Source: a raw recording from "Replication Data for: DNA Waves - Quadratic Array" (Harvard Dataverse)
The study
The authors push solutions of purified, stained DNA by pressure through a microfluidic channel holding a square array of fixed micropillars. DNA length (1 to about 166 kbp), concentration, buffer and pressure vary between recordings. It is cell-free: nothing is alive or enzymatically active.

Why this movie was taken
It is one condition in a pressure series (10 to 2000 mbar among the listed movies) and was not chosen for what it shows. 5 kbp DNA, 422 ng/µL, in 5x TE with beta-mercaptoethanol (inferred 3%), at nominally 1000 mbar; when pressure was switched on or off is unknown. Widefield fluorescence, 10x, mid-array (inferred). Grey is DNA-bound dye (YOYO-1), roughly following local DNA amount and illumination; pillars (about 18 µm pitch) and walls are dark. About 1.60 µm/pixel (inferred). Consecutive raw frames, 225, 101.7 ms apart, exposure 100 ms, 18.52 to 41.31 s of a 60 s recording. Flow direction is not recorded; fluid can pass several pillars between frames, fast motion blurs, and single molecules are not resolved. One fixed contrast, gamma 0.8; brightness is not comparable between movies.

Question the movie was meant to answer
Under this condition, how is DNA fluorescence distributed between the pillars, and does that distribution change in space or time?

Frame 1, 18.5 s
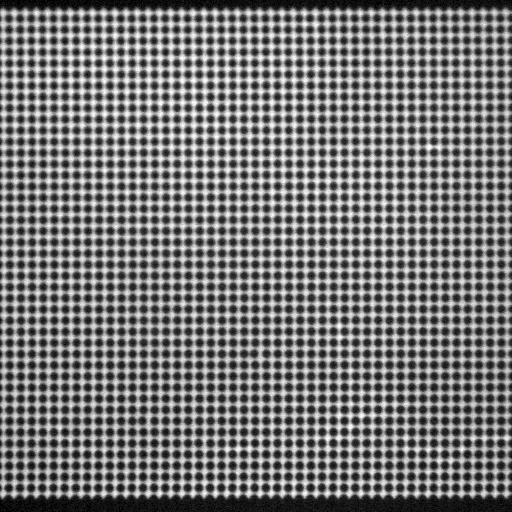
The system is a solution of 5 kbp DNA close to the crowding threshold, pushed by pressure through a square lattice of fixed pillars between two side walls. Each molecule is about 1.7 µm long if straightened and rests as a coil well under a micrometre across, far smaller than the gaps. Published values put 422 µg/mL anywhere from just below the concentration at which such coils touch (C/C* 0.64 at 327 µg/mL, PMC9611613) to nearly threefold above it (C* 152 µg/mL for 5.9 kbp, PMC6432451), so neighbours at most overlap modestly and should not entangle. Flow around pillars shears and stretches the coils, and thermal motion recoils them. In other work, concentrated long DNA driven fast enough through pillar arrays develops waves of uneven concentration (PMC10603618); short DNA relaxes quickly, so it should need stronger driving. The recording tests whether 1000 mbar is enough.

At this moment the DNA fills the array almost evenly. YOYO-1 signal occupies every interstice, strongest in the open spaces between four pillars and weaker in the narrow gaps between neighbours within a row, where pillar blur may contribute. I see no distinct waves or DNA-poor zones, only broad brightness differences that could reflect illumination or slight concentration differences. One frame cannot reveal whether fluid is moving, and the 100 ms exposure would average out fast, small fluctuations.

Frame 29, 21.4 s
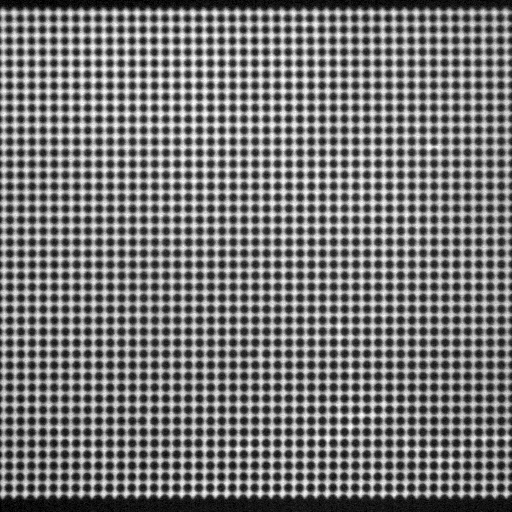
The DNA stays evenly spread from pillar to pillar over these three seconds, with no wave or depleted zone forming or travelling. The YOYO-1 signal keeps the same pattern, changing by less than about 0.5% in any row of interstices. Much of the broad brightness difference is probably uneven illumination, because a gentler version appears in companion recordings at 10 and 2000 mbar. A few percent of it is specific to this recording and runs as weak bands lengthwise along the channel, which fits slight differences in DNA concentration between lanes.

One interstice holds a compact bright spot throughout. The same spot sits in the same place in companion recordings from 10 to 2000 mbar, so it is probably a fabrication defect or permanently stuck material rather than a freshly caught DNA clump. Its neighbours look ordinary, so it is not seeding a wider disturbance.

I estimate that 5 kbp coils relax within a few milliseconds, or tens at most if scaled from the 1.43 s reported for roughly tenfold longer DNA in wave experiments (PMC10603618). This interval therefore spans many relaxation times. The evenness fits coils that recoil fast enough to avoid collective patterns, but uniform DNA would look the same flowing or still, and fluctuations shorter than the exposure would be averaged out.

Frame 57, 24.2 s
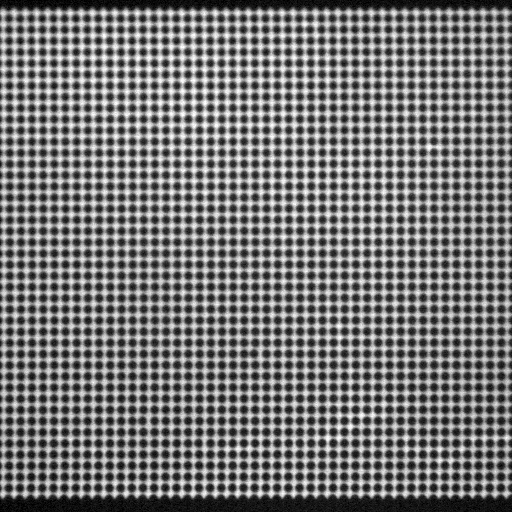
The DNA solution stays evenly spread at pillar scale over these 2.8 seconds: YOYO-1 signal still fills every interstice, no wave or depleted zone appears, and the fixed bright spot stays in its interstice. The 5 kbp coils show no build-up of concentration differences from pillar to pillar, at least none lasting longer than one exposure.

A much weaker change is under way across the channel. Since the start, signal in the central lanes has slipped by about 0.6 to 0.7%, while the lanes beside one wall have stayed level, and each lane changes equally along its length. Bleaching or lamp drift would probably dim all lanes together, as it does in a 25 mbar companion recording away from the walls. Lane-by-lane drift better fits a slow change in the DNA supplied to different lanes from upstream. That hints at moving fluid but does not prove it. If the fluid is flowing, the simplest reading is that coils stretched near pillars relax without organising their neighbours into a larger pattern.

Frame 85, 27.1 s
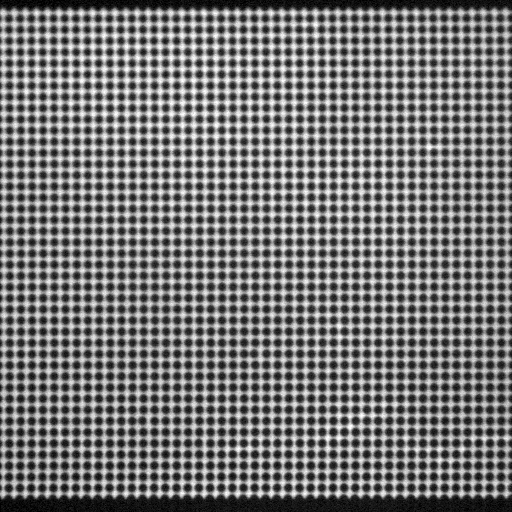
The DNA solution again shows no visible reorganisation. YOYO-1 signal stays evenly spread among the interstices, and the slightly brighter group of interstices toward one side wall neither travels nor spreads. A patch of concentrated DNA carried by flow should move or be replaced, and this group also occupies the same place in companion recordings at other pressures, so it is a fixed feature: probably a channel irregularity or stuck material. The slow drift between lanes continues, with signal in the central lanes now about 0.9% below the start.

Flow would have to carry the coils past a pillar within about one recoil time, probably a few milliseconds, for stretch to persist to the next one. If the fluid is moving, the evenness suggests that little stretch carries over, or that it is too weak to drive visible concentration waves. Flow itself remains undemonstrated.

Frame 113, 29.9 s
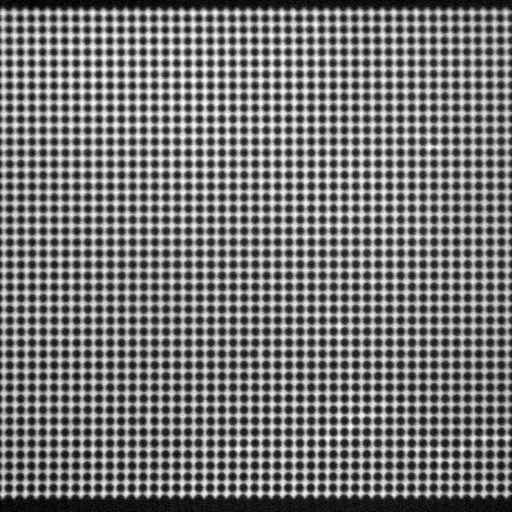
The DNA solution did not visibly change from pillar to pillar over these 2.8 seconds. YOYO-1 signal still fills every interstice, and the slightly brighter group toward one side wall and the isolated bright spot stay in place. With about 11 seconds now covered, a slow onset or occasional bursts of concentration waves look less likely, although waves too fast for the exposure remain possible.

The two walls do not look quite alike. The lanes beside the wall nearer the brighter group match those further in, but the outermost lane at the opposite wall is about 7% dimmer than lanes a few rows in, which a 10 mbar companion recording does not show. In other work, sheared or stretched polymers can migrate away from walls, leaving depleted layers. Loss at only one wall fits that poorly; uneven supply of DNA across the channel is a likelier reason, and slight defocus may add to it. A depleted layer about one coil thick would be far too thin to see here.

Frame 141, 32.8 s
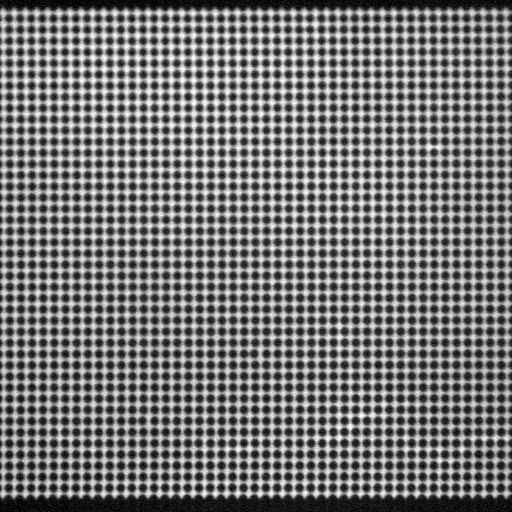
The DNA solution did not visibly change from pillar to pillar over these 2.8 seconds. YOYO-1 signal still fills the interstices evenly, and both the fixed bright spot and the slightly brighter group toward one side wall stay put. Across the channel the slow drift goes on: central lanes are about 1.4% below the start, while those beside one wall are about 0.2% above it.

Diffusion alone probably does not explain the evenness. I estimate that a 5 kbp coil diffuses at about 2 µm²/s, so it would need tens of seconds or more to wander one pillar spacing, and far longer to cross the bands of several lanes that differ here. Pillar-scale patches should therefore outlast many frames unless flow mixed them or carried them away. Seeing none suggests that the pillars are not creating lasting differences, while the weak differences between lanes probably arrive with the fluid. Patches sweeping past within one exposure would still blur into an even signal, and the frames still do not show directly whether the fluid is flowing.

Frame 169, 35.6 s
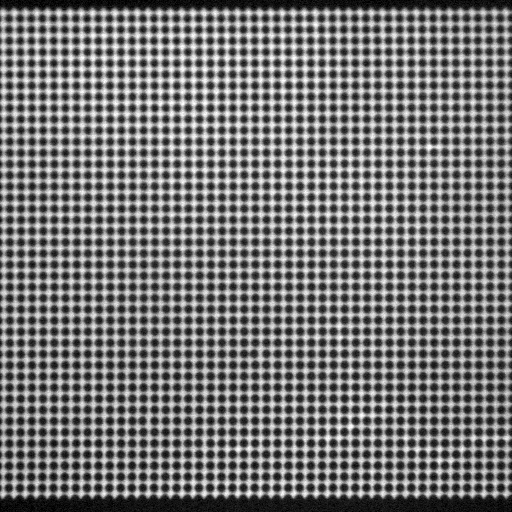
The DNA solution did not visibly change from pillar to pillar over these 2.8 seconds: YOYO-1 signal still fills the interstices evenly, and the fixed bright spot and the slightly brighter group toward one side wall stay put. With about 17 seconds now covered, the even state looks sustained rather than a lull between bursts. The only change is gradual, with central lanes now about 1.7% below the start and lanes beside one wall level.

The evenness also seems to hold around individual pillars, where the signal looks similar on all sides, with no obvious DNA-poor or DNA-rich pocket on one face. In other work on long DNA in a square array, vortices between pillars alternately collect and shed DNA and leave DNA-poor regions in the gaps along the flow direction (PMC10893274). If such zones exist here, they are not holding noticeably more or less DNA than the passing stream. That fits short coils that relax before they can build up lasting elastic stress, although pixel size and pillar blur could hide a small pocket, and still fluid would look the same.

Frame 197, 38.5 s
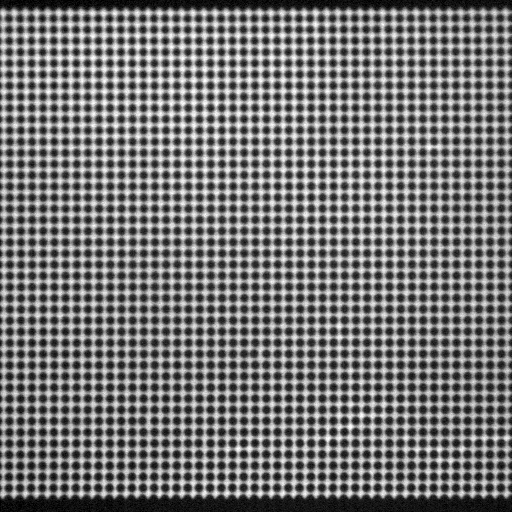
The DNA solution keeps its even pillar-scale distribution through these 2.8 seconds. YOYO-1 signal fills the interstices as before, with no wave or depleted zone, and the slightly brighter group toward one side wall stays put. The slow drift between lanes has brought the central lanes to about 1.9% below the start.

One compact speck beside a mid-array pillar stands out at 37.0 s for a single exposure and is absent 0.1 s earlier and later. It could be a stained DNA clump that lodged briefly and was swept off, which would hint at flow. However, a clump carried freely at high speed should smear into a streak during the 100 ms exposure, and a fainter one-exposure speck appeared elsewhere at about 26.2 s, so stray camera hits are at least as likely. I would not treat it as evidence of flow. The surrounding interstices look unchanged, so whatever it was, it set off no wider concentration disturbance, in keeping with short coils whose stretch, if the fluid is moving, relaxes locally.

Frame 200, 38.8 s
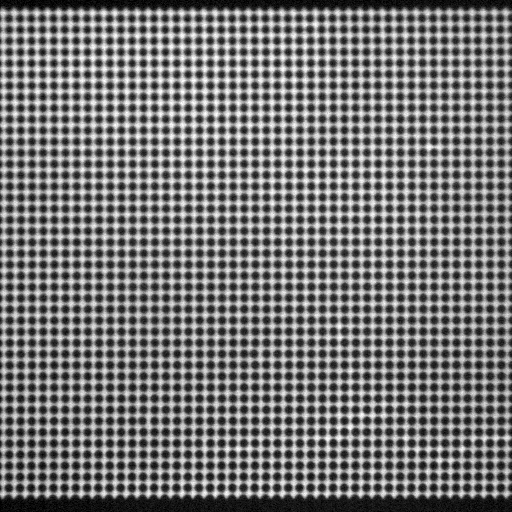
The DNA solution did not visibly change over these 0.3 seconds. YOYO-1 signal fills the interstices equally in consecutive frames, and the slightly brighter group toward one side wall stays put. Looking frame by frame tests for quicker changes than the earlier comparisons: a wave of concentrated DNA that outlasted one exposure should shift or reshape between neighbouring frames, and I see only grain-like flicker.

One narrow gap between two mid-array pillars is consistently dimmer than its neighbours, probably because a misshapen pillar or unstained debris partly fills it. The DNA around it looks ordinary, with no bright or depleted trail on any side. If fluid is moving, this small obstacle is not setting off a lasting concentration disturbance, which fits short coils that relax close to where they are stretched. Still fluid would look the same, so flow remains unproven.

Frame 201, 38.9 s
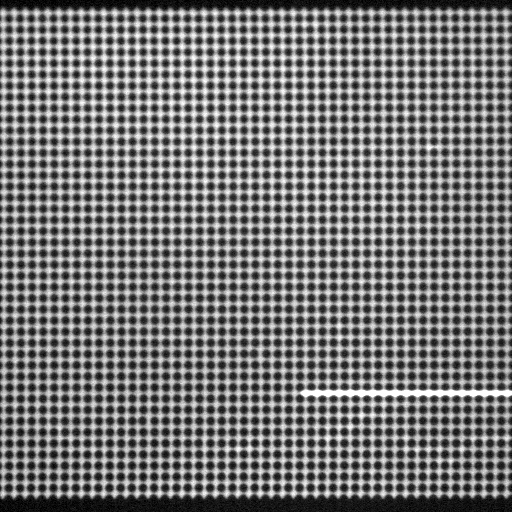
The DNA solution is flowing: a very bright particle, probably a large stained DNA clump, has been swept along one straight lane between pillar rows, parallel to the side walls. Its 100 ms track runs past about 19 pillars and out of the field. The track's edge follows the pillar outlines, which argues against a camera line artefact. This settles what earlier notes left open.

That distance, roughly 340 µm, puts its speed at about 3.4 mm/s or more, so fluid in this lane probably passes a pillar in 5 ms or less. That is close to my estimate for coil recoil, so some stretch could carry over between pillars.

The lane held no track just before, so the particle probably entered from the field edge and stopped being recorded mid-array when the exposure ended. The next frame should then show it continuing inward. DNA in neighbouring lanes stays even, so no visible concentration wave accompanies it.

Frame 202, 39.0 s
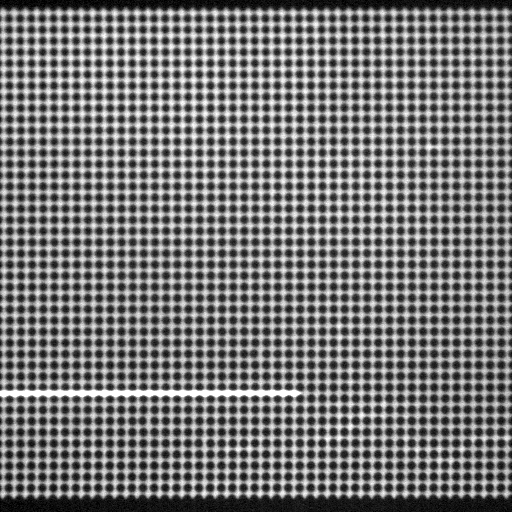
The DNA solution carries the bright particle onward in the same lane, confirming the prediction: its new track starts where the last one stopped and runs out at the opposite field edge. This fixes the flow direction, and the roughly 27 pillars crossed raise the minimum speed to about 4.8 mm/s, or under 4 ms per pillar.

The particle crossed all 46 or so pillars without switching lanes, so flow here is probably straight and orderly, although its size may confine it. The lane behind it looks even again, with no lasting wake, but disturbed DNA would travel downstream at a similar speed and could stay hidden in the track.

With gaps of about 4 µm in closely similar arrays (PMC10893274), I estimate shear rates near 1000 per second or more, enough to stretch coils that recoil in milliseconds. Transit past a pillar now looks comparable to recoil, so stretch may persist from one pillar to the next without organising visible waves, though patches moving at this speed would blur within one exposure.

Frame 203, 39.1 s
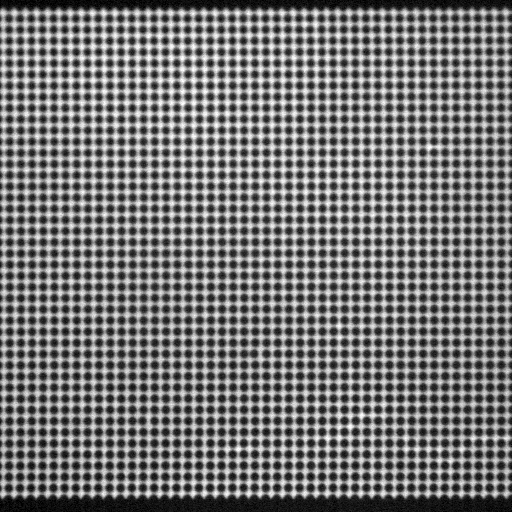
The DNA solution has carried the bright particle out of the field, and the lane it used is again as evenly filled as its neighbours. The particle left no visible DNA stuck to the pillars and no lasting depletion along its path, so it probably stayed intact and passed without clogging the narrow gaps. A wake moving with the fluid could have left the field along with it.

Knowing that fluid flows also sharpens the reading of the steady features. At 4.8 mm/s or more, fluid in this lane moves at least 27 pillars per frame. If other lanes are similar, the slightly brighter group near one side wall cannot be a drifting parcel of DNA; a channel irregularity or stuck material remains most likely. The weak lengthwise bands are different: fast flow would draw any unevenness in the incoming DNA into streams along the lanes, so they probably reflect supply from upstream. The flowing 5 kbp coils therefore show an even average distribution from pillar to pillar, though fast moving patches could still be blurred away.

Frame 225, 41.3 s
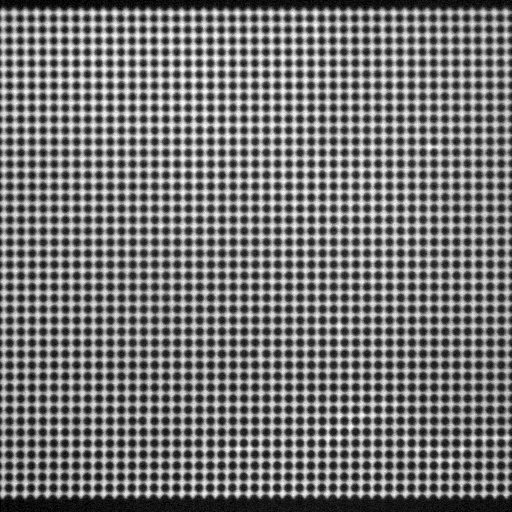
The flowing DNA keeps its even pillar-scale distribution to the end of the clip. During these 2.2 seconds YOYO-1 signal fills the interstices as before, no wave or depleted zone appears, and no delayed disturbance follows the particle's passage. If the particle's speed represents the bulk flow, fluid crosses the field in under 0.2 seconds, so this interval sampled more than ten separate fillings of the array. That short stay leaves each coil little time to bleach here; the overall loss of about 1% over the clip, reaching 2% in central lanes and absent beside one wall, more likely tracks a slow change in the incoming DNA.

Over nearly 23 seconds, then, 5 kbp DNA at 1000 mbar shows a nearly uniform time-averaged distribution with weak, slowly shifting bands along the flow. The coils are probably stretched near pillars, but my estimate of recoil time relative to flow (Deborah number of order 1 to 10) falls well below the 120 to 230 at which waves of longer DNA began in triangular-pillar arrays (PMC10603618). Their elastic stress seems too weak or short-lived to organise stationary or slowly moving waves. Patches travelling with the fluid would smear over at least 27 pillars per exposure, so this movie cannot exclude them. Flow itself was shown directly only around 39 seconds.

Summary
Pressure pushes a cell-free solution of 5 kbp DNA, near the concentration at which coils begin to overlap, through a pillar lattice. Flow around the pillars should shear and stretch the coils, and thermal motion recoils them, probably within milliseconds. From 18.5 to 38.8 s, YOYO-1 signal filled the interstices evenly. A bright spot and a slightly brighter group of interstices toward one side wall stayed fixed. Weak bands along the channel shifted slowly: by the end, signal had fallen about 2% in central lanes but not beside one wall. Point-like specks, each lasting one exposure at 26.2 and 37.0 s, were probably stray camera hits.

At 38.9 and 39.0 s, a very bright particle, probably a stained DNA clump, crossed the field along one lane parallel to the walls. It moved at about 4.8 mm/s or more, under 4 ms per pillar, which showed directly that fluid was flowing and in which direction. By 39.1 s its lane matched its neighbours, and the pillar-scale distribution stayed even to 41.3 s. Coils are probably stretched as they pass, without organising stationary or slow waves. Molecular stretch itself was never visible.

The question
DNA fluorescence is distributed almost uniformly from pillar to pillar and along the flow, with no depleted zones or slow waves. Across the channel it differs by a few percent in bands several lanes wide, beyond the brightness profile shared with recordings at 10 and 2000 mbar, and these bands drift by up to about 2% over 23 s. Since they look the same along the flow, they probably come from uneven DNA supply; similar lengthwise stripes elsewhere were attributed to sample concentration and focusing in the inlet (PMC10893274). The small fixed bright and dim spots recur at other pressures, so they are not flow patterns.

The movie answers clearly for the time-averaged distribution at pillar scale and above, but only partly overall. The 38.9 and 39.0 s frames show that something carried by the flow can cross at least 27 pillars per exposure, so fast patches would blur away. Flow was shown directly only then, and one pressure cannot locate a threshold for waves. A companion recording at 2000 mbar with 19 ms exposures also shows no waves.

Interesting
1. The particle kept to one lane across about 46 pillars. This could mean orderly flow without sideways mixing, or a particle too large to change lanes. The persistence of bands along the lanes favours little sideways mixing. I am confident of the path, but not of what it says about the coils. Sparse small beads imaged with brief, strobed light would test this and measure lane speeds.

2. DNA stays even although its passage time per pillar (under 4 ms if bulk flow matches the particle) is close to my estimated recoil time. Waves of longer DNA began only when recoil was at least a hundred times slower than passage (PMC10603618), so elastic stress here is probably too small, though blurred waves remain possible. Confidence is moderate. Measured relaxation times, submillisecond exposures and longer DNA at matched flow would separate these.

3. Signal drifts differently in different lanes. Slow change in the incoming DNA is the simplest cause, because bleaching or lamp drift should not respect lanes; I am confident of the drift, less so of its cause. Imaging the inlet at the same time, or adding an even reference dye, would tell.

